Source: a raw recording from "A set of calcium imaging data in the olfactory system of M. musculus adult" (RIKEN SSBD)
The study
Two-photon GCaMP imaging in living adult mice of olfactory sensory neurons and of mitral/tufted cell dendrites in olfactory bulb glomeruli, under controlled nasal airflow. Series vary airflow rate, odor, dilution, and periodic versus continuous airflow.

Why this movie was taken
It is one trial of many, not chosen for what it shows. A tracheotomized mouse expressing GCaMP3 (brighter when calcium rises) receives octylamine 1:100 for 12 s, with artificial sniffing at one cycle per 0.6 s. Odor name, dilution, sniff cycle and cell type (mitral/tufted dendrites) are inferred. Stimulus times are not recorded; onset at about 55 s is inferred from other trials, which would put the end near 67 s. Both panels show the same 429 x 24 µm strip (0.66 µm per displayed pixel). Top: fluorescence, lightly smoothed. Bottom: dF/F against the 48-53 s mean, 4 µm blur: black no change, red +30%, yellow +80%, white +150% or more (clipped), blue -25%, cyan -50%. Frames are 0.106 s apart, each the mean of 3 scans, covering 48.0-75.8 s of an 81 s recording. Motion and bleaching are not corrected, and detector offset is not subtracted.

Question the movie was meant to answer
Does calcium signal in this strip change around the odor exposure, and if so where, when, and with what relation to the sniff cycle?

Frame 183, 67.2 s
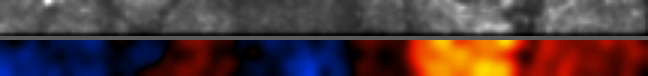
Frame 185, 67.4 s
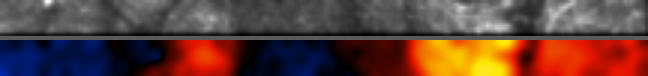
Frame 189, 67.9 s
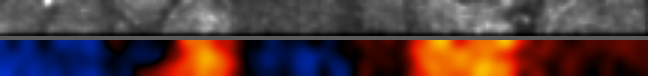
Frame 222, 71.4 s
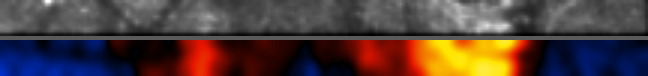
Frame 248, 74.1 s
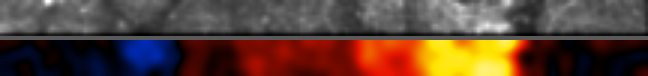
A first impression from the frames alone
Local calcium rise at the inferred odor end, stronger than anything there during odor. Seen: after modest odor-period activity, this neuropil climbs from about 9% at 67.2-67.3 s to 28% at 67.4 s, passes through a sniff when it should fall, peaks near 49% at 68.5 s with a hotter core, and fades over several seconds. The adjoining wedge and far end stay at or below baseline, although wedge and this neuropil were active together at about 59-61 s. Established: rebound after inhibition and odor-off responses occur in the bulb. Inference: the rise starts while the outermost compartment is failing but the neighbour still responds fully, so release from inhibition linked to the outermost glomerulus is possible, as is a receptor input favoured at falling concentration. The split from the wedge suggests two functional tufts.

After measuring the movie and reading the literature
One patch brightens when the odor probably ends
In one recording from a mouse's olfactory bulb, one small patch of output-cell branches gave its largest calcium signal at the probable end of the smell, a known type of "odor-off" response, and its sniff rhythm had already shifted by half a cycle several seconds earlier.

This is one event in one trial. Valve time, repeats, blanks, other odor durations and dilutions were not available, so the cause is untested.

Mitral and tufted cells gather smell input in glomeruli. Several compartments of this strip brighten when octylamine presumably arrives, near 55.4 s. One patch beside a bright wedge answers later. It averages 15-19% above baseline through 62-67 s, climbs to a sniff-averaged 59% at 68.3 s, and fades by half by 72 s. Of 36 equal bins along the strip, only its 3 adjacent bins rise by more than 20 points at this time; 11 fall by more than 10. The rise is in the raw fluorescence, is bounded by the wedge and the dim middle, and is not motion, saturation or averaging.

Two parts of the first report need correcting. The climb at 67.2-67.35 s is the ordinary upstroke of a sniff; the true departure is at about 67.45 s. And the outermost region does not reliably fail first: depending on which sniffs serve as template it leads by one frame, ties, or follows by 0.4 s.

On cause, the patch flashed at odor onset and then sank almost to baseline while other regions were strongest, and the middle's sniff signal was damped until after the odor. This suggests broad inhibition that lifts at odor end and exposes remaining drive. Against a simple version, the patch and the outermost region fell together from 60 to 62 s, and other work finds suppression mostly already present in the input (PMC8059884). True rebound is unlikely, since the patch was above baseline beforehand. A strong rival is slow clearance of odor onto an input that prefers lower concentrations.

One feature was not in the first report. The patch's sniff modulation inverts during odor, peaking at 0.148 instead of 0.445 s of the 0.6 s cycle, and stays so through the burst and its decay. The same 3 bins, of 31 that could be tested, show it. I withdraw an earlier reading that the neighbour does likewise after offset: its fits are too weak. The burst does not enlarge the sniff modulation, so a link between inversion and burst is unproven.

Offset responses of mitral/tufted glomeruli are known. The nearest paper opened finds OFF patterns opposite to ON patterns, lasting seconds, and proposes release from inhibition (PMC13066794). Another shows OFF responses tracking odor duration (PMC3578271). The burst is therefore a clean single case of a known kind. What may be new is the preceding inversion, which the unseen source paper may already report.

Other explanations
1. Concentration window: an input weak at full odor (non-monotonic dose response, or receptor-neuron block) and strong as octylamine clears. FOR: brief response at onset, long one at offset; x 360-398 and the neighbour peak later, near 74.5 s (63% and 114%); the neighbour stays near 100%, compatible with lingering odor. AGAINST: no concentration record; persistent firing would also hold the neighbour up. About 35%, overlapping with the best explanation because inhibition can create such a dose response.

2. Intrinsic post-inhibitory rebound. FOR: timing. AGAINST: the patch averaged 15-19% above baseline beforehand, though sniff troughs touched about 3%. About 7%.

3. Long-latency ON response or spontaneous event coinciding by chance. FOR: single trial; the wedge fluctuates by up to 27 points before odor; other late slow rises occur. AGAINST: near-coincidence with the outermost region's collapse about 12 s after onset. About 13%.

4. Airflow or pressure change at valve closure. FOR: left-end sniff amplitude drops from 9.8 to 5.3. AGAINST: its phase is unchanged, and 20 of 23 usable bins keep their phase. About 4%.

5. Motion, focus, saturation, bleed or detector undershoot. AGAINST: shift test, common drift, sharp borders, raw gray panel; an inverted copy of bright neighbours should have appeared at 56-58 s, when they oscillate strongest, but the patch then keeps its normal phase, 0.44 s, and dark gaps do not invert. Under 2%.

Two tufts of one glomerulus (reader): a dark line and different time courses fit two glomeruli at least as well; undecidable in a 24 um strip.

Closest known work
NEAREST: PMC13066794 (passages opened): two-photon imaging of mitral/tufted glomerular dendrites in mice. Same: after odor end, distinct glomeruli become active, ON and OFF patterns are anticorrelated, OFF states last seconds, and release from odor-evoked inhibition is proposed. Differs: population analysis, 5 s odors, GCaMP6f; my keyword search found respiration only in the introduction. Left as new: at most the sniff-phase inversion preceding the OFF response, in one patch.

PMC3578271 (passages opened): OFF responses follow the offset when duration is changed; 2% of 91 responding glomerular regions were OFF. Dye-loaded juxtaglomerular cells and neuropil; no sniff-resolved timing in passages read.

PMC11908152 (passages opened): nearly half of mitral/tufted glomeruli lose response at high concentration, explained by inhibition. Steady responses, not offset.

PMC12236928 (passages opened): output of later-activated glomeruli is suppressed by earlier ones. No offset burst in passages read.

PMC8059884 (passages opened): suppression is usually already present in the glutamate input, which speaks against assuming lateral inhibition here.

PMC3610170 (passages opened): apparent offset responses can come from sniff bursts in awake mice; unlikely here as the sniff period stays constant.

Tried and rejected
Outermost region as leader: order depends on the template window. Patch versus outermost slow correlation: r = -0.58 over the odor period but +0.19 for 58-67 s, so no one-to-one inhibitory link. Neighbour's phase switch after offset: withdrawn for weak fits. Motion: rejected by the shift test. Inverted detector copy of neighbours: rejected by the 56-58 s window and the dark gaps. Sniff period change: fits stay near 0.60 s where the signal is strong. First rise at 67.2 s as event onset: it is the normal upstroke. Averaging: each frame is the mean of 3 scans, about 5.7 frames per sniff, which can blur timing by about a frame but cannot invert 3 bins and leave 28 unchanged. Excerpting: the movie stops at 75.8 of 81 s, so late regions' ends are unseen; the patch's rise and decay are inside it. Baseline choice sets percentages, not the rise, which is visible in raw gray frames.

